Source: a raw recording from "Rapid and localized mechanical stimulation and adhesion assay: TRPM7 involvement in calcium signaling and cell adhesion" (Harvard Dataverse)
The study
The authors built a device that vibrates the gel beside a cell with a glass probe, and used it to study calcium signalling in human umbilical vein endothelial cells (HUVECs) on gels with different coatings, or treated with TRPM7 or non-targeting siRNA.

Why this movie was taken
It is one of many recordings made to compare conditions. This is the control: 20 kPa polyacrylamide, crosslinker-activated and fully fibronectin-coated, no siRNA, 37 °C. Left: DIC. Right: same field, YPet/ECFP ratio of the Cameleon sensor (higher = more calcium), log colour scale: blue ≤1.5, cyan 2.0, green 2.7, yellow 3.7, red ≥5. Brightness follows sensor fluorescence; colour in dim areas is unreliable. 40x widefield, about 0.4 µm per pixel (inferred). There are 26 unevenly spaced frames: every 30 s from 0 to 120 s (frames 1-5), a pause, then 218 s (frame 6), 4-5 s steps to 232 s, 10 s steps to 342 s and 30 s steps to 522 s. The probe, set about 6 µm from the cell edge, vibrated briefly (about 207 Hz) during the pause and was lifted. The vibration is not filmed and the probe position is not logged. No bleach or drift correction.

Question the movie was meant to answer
Does the cell's calcium ratio change after local vibration of the gel, and if so where, how much and for how long?

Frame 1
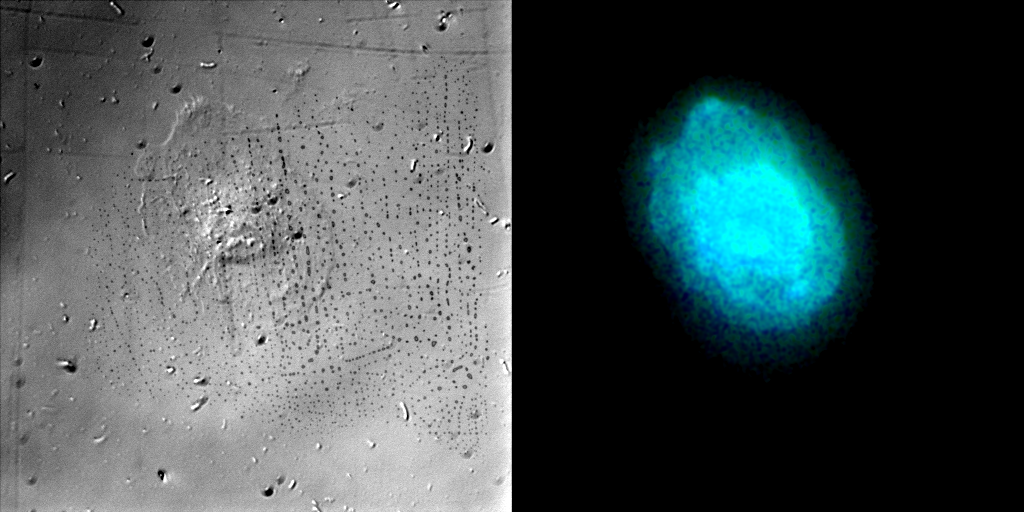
This is a single human umbilical vein endothelial cell, a type that lines vessels and senses mechanical force. Here it is well spread on fibronectin-coated gel, with a thick, granular central body around the nucleus thinning into a broad lamella with a ruffled-looking margin at one end. Integrins bind the fibronectin and link it to actin, so movement of the gel should pull on the adhesions, cytoskeleton and membrane. Endothelial cells normally hold cytosolic calcium near 100 nM by pumping it out of the cell and into the ER. Force can open stretch-sensitive channels, with TRPM7 a candidate in this study, and the entering calcium may be amplified by IP3-receptor release from the ER. Cameleon reports this because calcium-loaded calmodulin wraps its M13 peptide, increasing energy transfer from ECFP to YPet and raising the ratio.

The cell is probably at rest: the ratio is near 2, low on the scale and nearly even from centre to lamella. The one local departure is an oval patch of roughly nuclear size in the granular body, which reads only about 3% above its surroundings, so it may be a local sensor or optical difference rather than calcium. The brighter centre mainly reflects more sensor in thicker cytoplasm, and the speckle in the dim periphery is unreliable. One frame cannot show that this baseline is steady; the next four, before vibration, will test that.

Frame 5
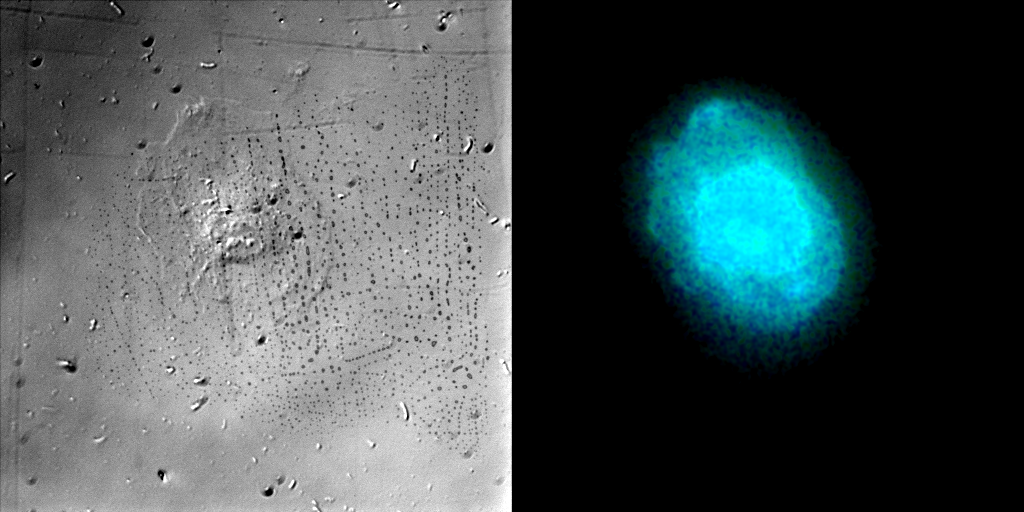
The cell holds its calcium steady at rest. Across all five baseline frames the Cameleon ratio stays at 1.9-2.0 from the perinuclear body to the lamella, with no spike or wave. The only lasting local feature is the oval central patch, which keeps the same 2-3% excess in every frame. By the acquisition schedule, this fifth frame falls at about 120 s, not the labelled 84 s, and is the last before vibration.

A flat ratio means calcium leak into the cytosol is balanced by removal, probably by plasma-membrane and ER pumps. Brief events could still fall between the 30 s samples. Unstimulated endothelial cells can oscillate spontaneously, but this one shows no sign of it, so a clear rise afterwards would be easier to link to the stimulus.

The cell is not inert: its ruffled margin draws back by about 1.5 µm over these two minutes while the rest of the footprint nearly holds, probably through local actin turnover. Withdrawal at this end is therefore already under way before any stimulus. The lamella's sensor signal dims by about 2% without a ratio shift, so mild bleaching, thickness or focus is likelier than calcium.

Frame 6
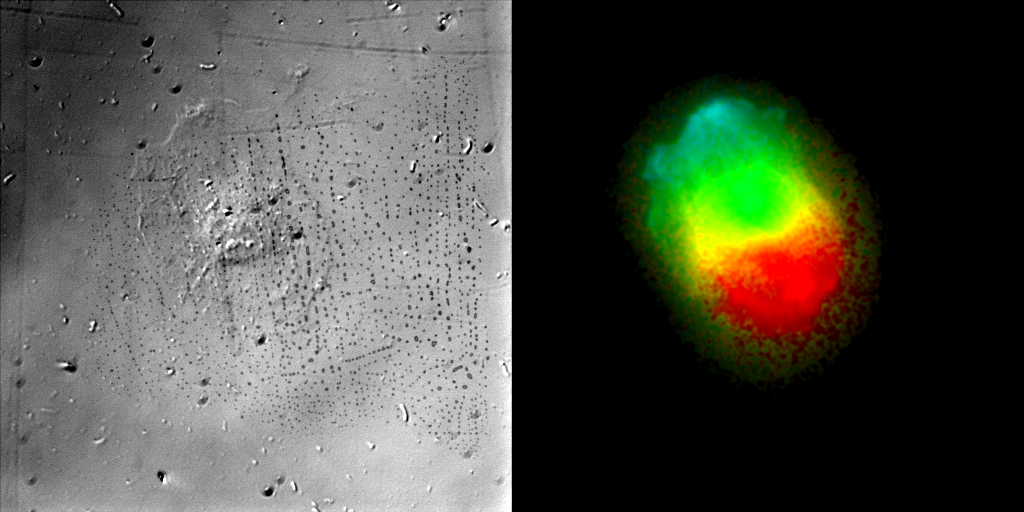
The cell's cytosolic calcium has risen steeply at one end. In this first frame after vibration, about 218 s by the schedule, the Cameleon ratio is 5 or more (off the scale) in the lamella opposite the ruffled margin. It falls through about 3.7 to 2.7 in the central body and to 2.1-2.4 at the ruffled end, so even the far end is already slightly above its resting value. After the flat baseline, a stimulus response is the likeliest reading, though a spontaneous event during the unfilmed pause is possible.

Calcium probably entered through stretch-sensitive channels where the gel pulled hardest, perhaps amplified by ER release. The probe was probably near the high end: the group's earlier account of such a device puts it on this side of the imaged cell [PMC3203865], and loose debris on the gel beyond this end has been displaced. A small refractile fold has also appeared on the margin of this lamella, as local strain or membrane folding could produce. Elevated ratio extends further along the flanks than through the centre, so the perinuclear region may lag. This could be a spreading wave or a sustained local source; the frames 4-5 s apart should distinguish them. The footprint is otherwise intact, which argues against gross damage but not a small membrane tear.

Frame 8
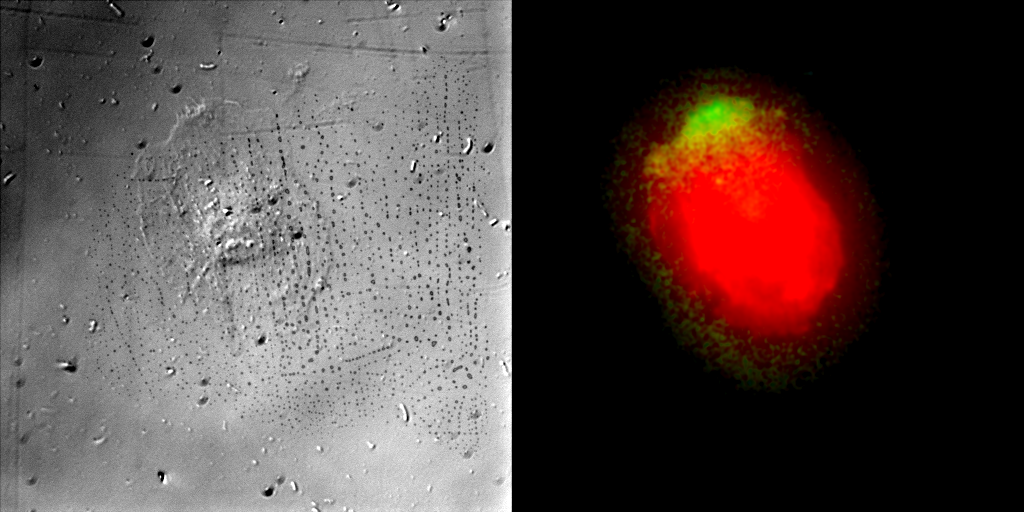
The calcium rise spreads through almost the whole cell, while the lamella where it was first seen stays high. By the schedule only about 9 s pass. The zone with a ratio near 5 advances across the central body toward the ruffled end at roughly 4-5 µm/s, assuming the inferred scale. A lower level, near 3.7, runs ahead at up to about 10 µm/s in the first 4 s, so the front is graded rather than sharp. The ruffled tip rises too, from about 2.1-2.3 to 3-3.5, but remains lowest.

This is a spreading wave without recovery behind it. Calcium diffusing through buffered cytoplasm might cover part of this distance. The pace and high ratio far from the origin suggest that IP3 receptors on the ER, sensitised by arriving calcium, are relaying the signal. In HUVECs stimulated this way, blocking phospholipase C or emptying the ER left mainly local responses near the probe [PMC3203865], which supports such a relay. Continued entry could also contribute, and the ratio cannot separate the two. The saturated scale also hides any further rise or slight fall at the origin.

The flanks lead again and a central wedge on the ruffled side of the granular body catches up within seconds, supporting a perinuclear delay. The cell shows no obvious contraction.

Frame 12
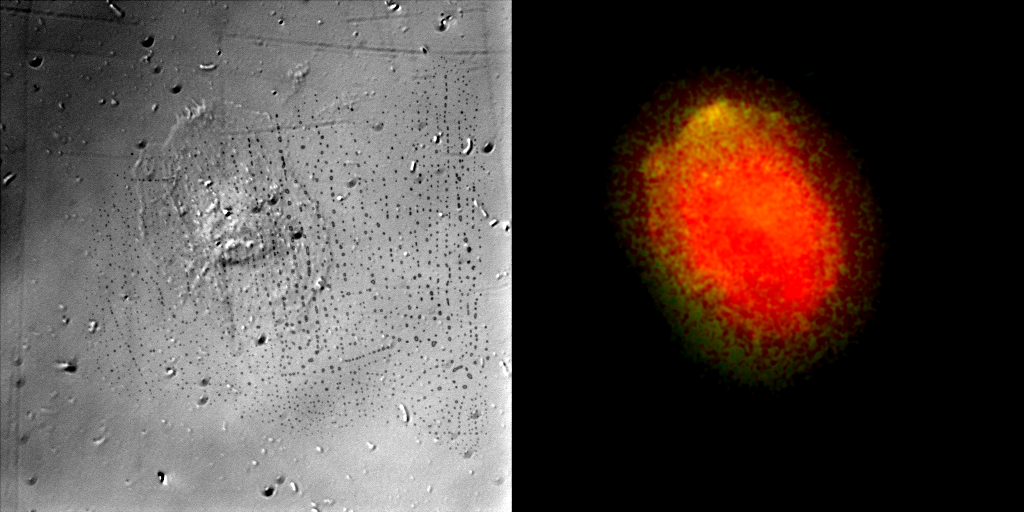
The cell completes its calcium wave and then begins to clear it. By the schedule this interval runs from about 227 to 262 s. The ruffled tip climbs from 3-3.5 to above 4 within 5 s, and by 242 s the cell body and this tip are at 5 or more. By 252 s the tip and centre are falling, so at the tip net gain turns to net removal somewhere between 232 and 252 s.

Visible recovery starts where the wave arrived last: by 262 s the ruffled end drops to about 4.1, the centre to about 4.6, while the part of the body toward the origin stays near 4.9. A simple travelling pulse would recover at its origin first. Probably the origin received more calcium, its higher peak hidden by saturation, or entry continues there. A central patch, late to rise, also falls early, consistent with a lower peak there.

ER and plasma-membrane pumps probably drive the fall as calcium inhibits IP3 receptors. The fall, with the cell's outline holding, argues against a large, unsealed tear. The refractile fold on the origin margin persists through this interval, the clearest local mark on cell shape.

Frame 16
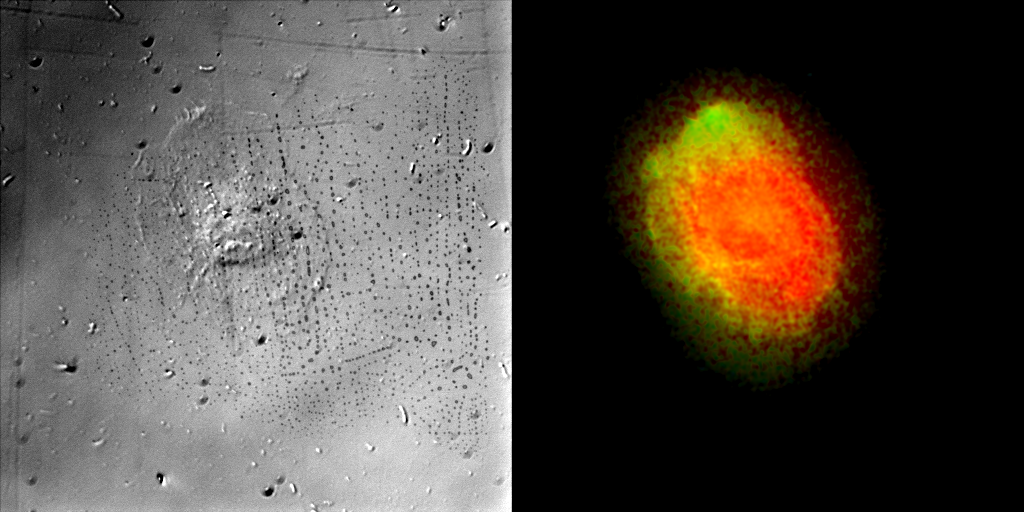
The cell keeps clearing calcium, but slowly and unevenly; by the schedule this interval runs from about 262 to 302 s. The ruffled tip falls fastest, from about 4.1 to 3.5 within some 20 s, then nearly levels off at 3.4-3.6. One flank follows, to about 4. Most of the body remains above 4, and the lamella where calcium was first seen stays near 5 until about 280 s before easing to about 4.6. Its apparent firming at 272 s is too small to call a second release.

The gradient from origin to ruffled end therefore persists more than 80 s after the first post-vibration frame, with even the tip well above its resting value near 2. Thin margins probably clear sooner because they have more plasma-membrane pump area per volume, while continued entry, possibly store-operated, could sustain the origin. Cameleon's slow calcium release and the clipped scale may exaggerate this persistence.

A higher crescent in the granular body now stands out beside the adjacent flank. It lies on the oval patch that already read about 3% high at rest, and its excess is only about 4-5% now, so most of it is probably a standing local difference in the sensor reading, with at most slightly slower clearance there. The origin margin keeps its refractile fold, and the cell shows no clear contraction.

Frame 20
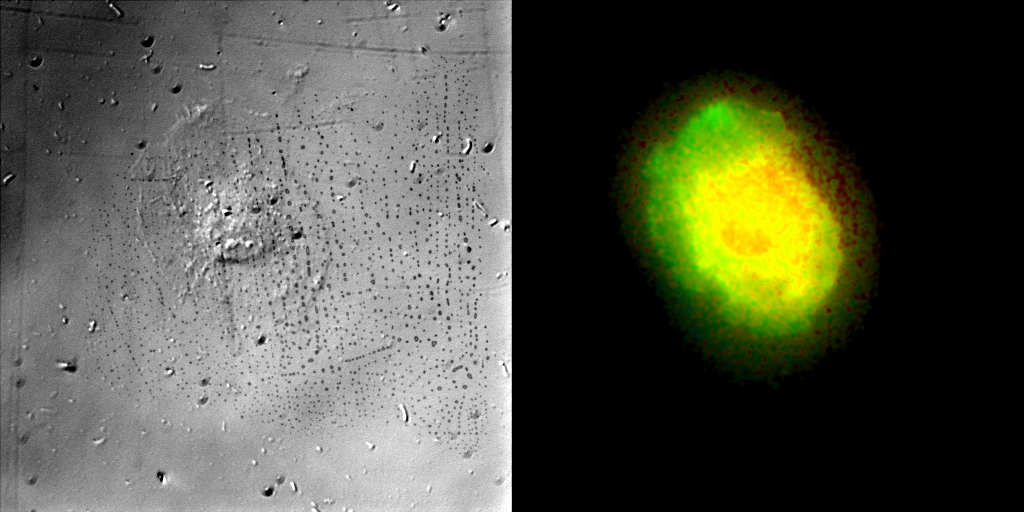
The cell now clears calcium throughout, and the origin loses its lead. By the schedule this interval runs from about 302 to 342 s. The lamella where the rise was first seen falls from about 4.6 to 3.6, the body from about 4.4 to 3.7, and the ruffled tip only from about 3.5 to 3.0-3.1. The end-to-end gradient therefore halves, which weakens the case for strong continued entry at the origin. A larger starting load, now being pumped out or diffusing away, fits better, although weak entry could continue.

The oval patch in the granular body becomes easier to see, near 3.9, as its surroundings fall. Its excess over them is about 5%, against about 3% at rest, so it is mostly a standing offset rather than calcium left behind. It is of nuclear size and may be the nucleus: in another control cell from this set, an oval over the visible nucleus reads about 4-5% high both at rest and during recovery. Any extra delay from slow exchange through nuclear pores would be small.

Even the tip stays above rest near 2, so recovery is incomplete more than two minutes after the first post-vibration frame. The refractile fold at the origin margin becomes less prominent as calcium falls, and the cell keeps its footprint.

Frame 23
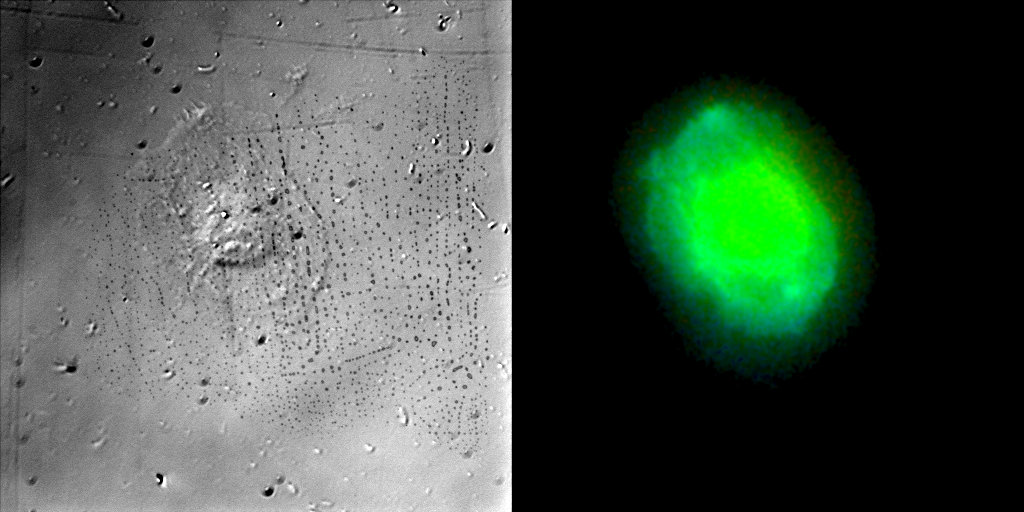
The cell is still returning toward rest, and its calcium pattern now runs from centre to edge rather than end to end. By the schedule this interval covers about 342 to 432 s. The central body falls from about 3.7 to 3.4, 3.0 and then 2.75. The lamella where the rise was first seen drops from about 3.6 to 2.4, now matching the ruffled tip, which falls from about 3.1 to 2.4. With origin and far end matched, strong continued entry at the origin becomes still less likely.

The central body loses most in the middle step and less in the last. Pumps that work more slowly at lower calcium would explain the smaller last step, while the sensor's own curve, flat near its top, may compress the first. Thick central cytoplasm lags the thin margins, probably because it has less pump-bearing membrane per volume; the nearly even baseline argues against a fixed difference between centre and margin on this scale. The oval patch is a separate case: it keeps a 4-6% excess throughout, little above its resting 3%, so it is weak evidence for slow nuclear exchange. No second rise appears in these 30 s samples, and the cell stays spread.

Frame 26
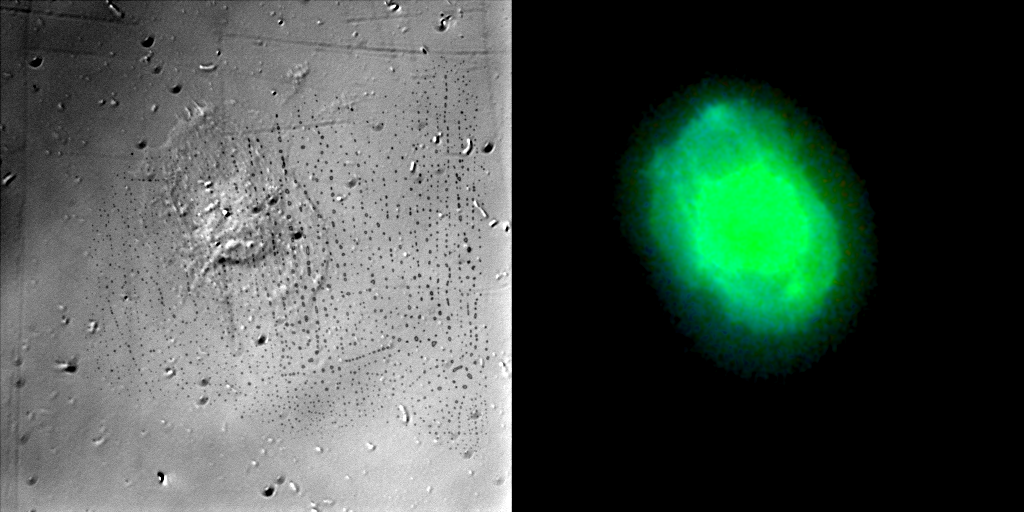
The cell is close to rest but has not quite reached it. By the schedule this final interval runs from about 432 to 522 s. The central body eases from about 2.75 to 2.5, and a slightly higher strip along one flank evens out. The ruffled tip drifts down from about 2.4 to 2.25. The lamella where the rise was first seen stops falling near 2.3 at 462 s, then reads about 2.45 and 2.4, so origin and centre nearly match while the ruffled end lies lowest.

Removal by pumps probably now only slightly exceeds leak and any remaining entry, such as store-operated refilling of the ER. The origin's small late upturn could reflect a little residual entry, but focus could also produce a change of this size. Uncorrected bleaching could also shift this late baseline, so a ratio a little above 2 is not firm evidence of lasting calcium entry.

In this cell, then, a flat baseline was followed by a rise that spread from one end to the whole cell and had not fully subsided five minutes after it was first caught. No second wave appears. The cell stays spread, although its ruffled margin has drawn back a few micrometres, a slow retreat that began before vibration, so it cannot be credited to the calcium rise.

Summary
This endothelial cell keeps resting calcium low by balancing leak against pumps. From 0 to 120 s its Cameleon ratio stayed near 2 throughout. By 218 s on the acquisition schedule (label 104 s), the first frame after vibration, the lamella opposite the ruffled margin was at 5 or more, while the ruffled end was only slightly raised, at 2.1-2.4. The high zone then crossed the cell at roughly 4-5 µm/s, with lower levels running ahead faster, and reached the ruffled tip by about 232-242 s. Probably force-gated entry started it and ER release through IP3 receptors relayed it. The ratio cannot show the source, but in HUVECs stimulated this way earlier, removing external calcium abolished most responses, and blocking phospholipase C or emptying the ER left mainly local ones [PMC3203865].

Decline was visible by 252 s, first at the ruffled end. The end-to-end gradient persisted to about 300 s, halved by 342 s (label 397 s) and gave way to a centre-to-edge gradient. At 522 s the centre was near 2.5 and the ends 2.25-2.4, slightly above rest. Pumps probably drove this clearance. The cell stayed spread; a small refractile fold appeared on the origin margin across the pause and later became less prominent, and the ruffled margin slowly drew back, a retreat that began before vibration.

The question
The movie answers this partly. Calcium clearly changed across the vibration pause: the five baseline frames are flat, and frame 6 (label 104 s) is steeply raised at one end. Where: it began, or was first caught, in the lamella opposite the ruffled margin, and frames 7-10 show it filling the cell. That end is probably the probe side: the group's earlier device paper places the probe there [PMC3203865], debris on the gel beyond it was displaced, and in two other control cells the rise was confined to the same side of the field. How much: from near 2 to at least 5 everywhere, with the true peak clipped; a ratio is not a concentration. How long: most of the fall came by frame 23 (432 s), but recovery was incomplete at frame 26 (522 s), whereas another control cell with a whole-cell rise was nearly back to rest 75 s after its first post-vibration frame. The unfilmed onset, the unlogged probe position and the lack of an unstimulated comparison leave causation likely but unproven.

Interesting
1. The flanks led the centre during the rise, and the lagging wedge lay on the ruffled side of the granular body. The oval patch that seemed to stay high during recovery is a different region and already read about 3% high at rest, rising only to 4-6%. It is therefore mostly a standing offset, possibly of the nucleus, and little evidence for slow nuclear exchange. A nuclear stain with nuclear-targeted and nuclear-excluded sensors would test what remains.

2. Recovery started where the wave arrived last, while the origin stayed high. The order of visible fall is clear, but clipping obscures its cause. A larger calcium load at the origin fits better than strong sustained entry, because the origin later matched the far end. Removing external calcium, or blocking store-operated entry, after the peak would separate these, ideally with a lower-affinity sensor.

3. This cell's rise went global, yet two control cells under the same nominal conditions showed only a local rise that faded without spreading. The entry may have to pass a threshold before ER release relays it, with moderate confidence; differences in probe distance or ER filling could set which cells pass. Grading the vibration in one cell, with and without phospholipase C blocked, would test it.

